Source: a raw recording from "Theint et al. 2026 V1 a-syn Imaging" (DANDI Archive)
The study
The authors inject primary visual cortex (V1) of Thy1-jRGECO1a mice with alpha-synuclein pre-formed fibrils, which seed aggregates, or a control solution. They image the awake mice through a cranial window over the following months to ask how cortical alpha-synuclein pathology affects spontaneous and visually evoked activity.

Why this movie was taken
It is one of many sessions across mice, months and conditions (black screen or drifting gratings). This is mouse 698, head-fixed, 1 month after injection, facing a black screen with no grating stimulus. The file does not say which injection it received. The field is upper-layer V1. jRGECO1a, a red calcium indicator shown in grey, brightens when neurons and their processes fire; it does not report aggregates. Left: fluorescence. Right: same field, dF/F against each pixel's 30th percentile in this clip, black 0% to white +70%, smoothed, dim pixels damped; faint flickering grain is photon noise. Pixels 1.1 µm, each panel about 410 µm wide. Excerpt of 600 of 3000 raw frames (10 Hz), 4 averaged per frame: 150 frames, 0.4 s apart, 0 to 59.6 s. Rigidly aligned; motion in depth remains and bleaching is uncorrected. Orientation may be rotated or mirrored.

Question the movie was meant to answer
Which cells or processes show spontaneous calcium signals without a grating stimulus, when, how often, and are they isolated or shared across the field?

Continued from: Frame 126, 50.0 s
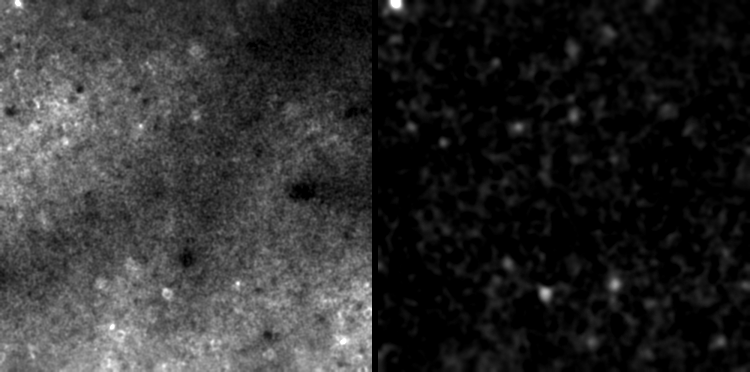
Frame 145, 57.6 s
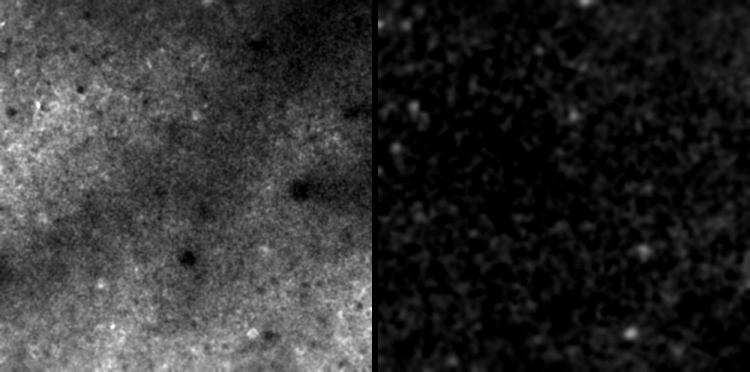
The network alternates between quiet spells and scattered bouts, then ends nearly silent. At 50.4 s an upper-middle soma gives one of the strongest flashes of the movie and is largely cleared 0.4 s later. The cells of 50.0 s are dark or weak by 51.2 s, when the diffuse background rises with few somata. By 52.4 s, different lower-edge neurons are raised, and a soma at the field edge fires from 52.4 to 53.2 s. The corner cell is bright again at 53.6 s after falling to a trace, suggesting a further burst.

A strong bout follows at 54.8-55.2 s: a lower cell leads, and the lower neuron of 50.0 s, only weakly raised at 53.6 s, joins it at 55.2 s with an upper soma. An elongated dense-group signal, probably one soma with a process or two abutting cells, is raised at 53.6 s, near baseline at 54.0 s and raised again at 55.2 s. All have faded by 56.4 s, consistent with calcium clearance.

Two recurrent rings do not follow the background. One in a lower corner is up at 51.2-52.0 s, peaking as the background falls, and again at 55.6-56.8 s across a background rise. Another near the lower vessel gap fires at 52.4 and 57.6 s with average or low background, having also fired at 49.6 s with a raised one. Real repeated bursts are therefore likelier than a returning focal plane.

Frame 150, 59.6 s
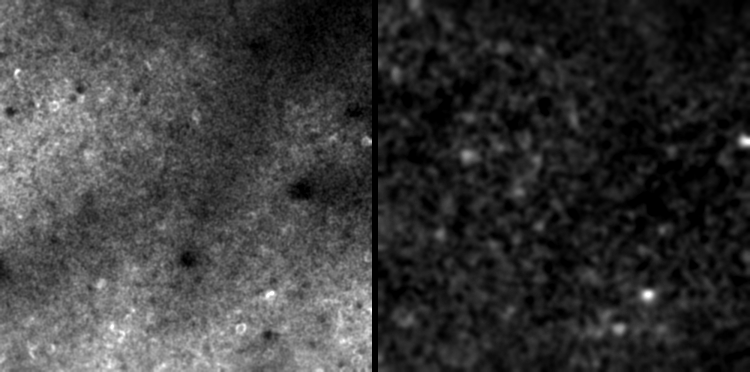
The network comes out of its near-silent spell with two strong, widely separated bursts. The ring near the lower vessel gap, raised at 57.6 s, fades at 58.0 s, when almost no cell is active. At 58.4 s the lower background rises with a brief signal in a lower-left ring, but the lower-corner ring of 56.4 s does not rise above its surroundings. At 58.8 s a small elongated signal beyond the smaller central gap appears briefly despite low background, perhaps a process or soma edge.

A different corner cell flares at 59.2 s. A lower-field neuron is about 30% raised at 59.2 s and 80% at 59.6 s, so its stepwise onset fits accumulating spikes. A soma at the field edge near a smaller vessel gap, the one that fired at 52.4-53.2 s, more than doubles its signal at 59.6 s. A weaker ring beside, but distinct from, the 57.6 s cell also rises.

Across this minute activity is sparse and staggered: about 235 clear somatic flashes come from roughly 126 cells, and 57 of those cells fire more than once. Cells overlap somewhat more than independent firing would give, but no single moment stands out beyond chance and nothing sweeps the network. This clip alone cannot link that pattern to alpha-synuclein.

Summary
Upper-layer V1 neurons fire without a grating, probably driven by recurrent, thalamic and arousal-related input. Each spike burst admits calcium that jRGECO1a reports as a somatic flash. Strong flashes lose about half their signal per 0.4 s view, and single bursts can vanish within one; in other Thy1-jRGECO1a mice half is lost in 0.11-0.18 s (PMC6181368). Signals lasting a second or more, such as at 30.0-31.2, 43.2-44.4 and 48.4-50.0 s, therefore imply sustained firing. Activity stayed sparse and kept changing hands, with about two somata strongly raised at any instant. Looser group firing came at 14.0-14.4 s, 34.8 s and 41.6 s, each with about nine to eleven clearly raised, separated cells. Near-silent moments occurred at 3.6, 11.2, 16.4, 46.8 and 58.0 s. The background swung by up to 9% within 0.4 s, most steeply at 24.0-24.4 s, while the rings kept their brightness above it. Shared neuropil activity can change that fast, but depth or brightness changes cannot be excluded.

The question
Largely answered for this minute. Spontaneous signals come from scattered somata in every part of the field, with a few elongated signals that may be processes. About 235 flashes exceeding 30% came from roughly 126 cells: 57 fired at least twice and 29 at least three times. The most active, at the upper margin of the dense group, fired nine times. Other clear repeaters are the ring below the largest vessel gap (30.0-31.2, 33.6-34.0 s), the lower ring (36.0-36.4, 37.2-38.0 s) and a corner cell (48.4-50.4, 53.6 s). Most flares are isolated or staggered. Sharing is weak: cells overlap somewhat more than in time-shuffled traces, but no single moment, including 34.8 s, exceeds what shuffling produces. Rates are for one minute only, and cells too dim or silent are not counted. Any alpha-synuclein effect is untestable here.

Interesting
1. Loose co-activations recruit mostly different, distant neurons (14.0-14.4, 34.8, 41.6 s). Weak arousal or movement drive could bias many cells at once. Confidence is moderate for the excess overlap, low for the cause. Two other mice, and this mouse at four months, overlapped beyond chance more clearly in similar minutes; treatment is unknown for all. Test all 3000 frames with pupil and running records.

2. Neighbouring neurons sometimes alternate: two dense-group cells take turns at 41.6-43.2 s, and beside the smaller central gap one fades as another rises at 48.4-49.2 s. This is not a clear general rule, because close pairs tend to brighten together, perhaps partly through shared neuropil light. Independent firing is the simplest explanation. Confidence in local inhibition is low. Test with neuropil-corrected correlations by distance, then interneuron silencing.

3. A compact spot near a lower-field ring stays about 1.6 times brighter than its surroundings in every frame, without flashes. It could be indicator trapped in lysosomes, known for jRGECO1a (PMC4846379, PMC6181368), an overfilled or unhealthy neuron, tonically high calcium, or autofluorescence. I am sure it persists, not why. Check emission in a second channel, track it across months, and register it to post-mortem phospho-synuclein staining.

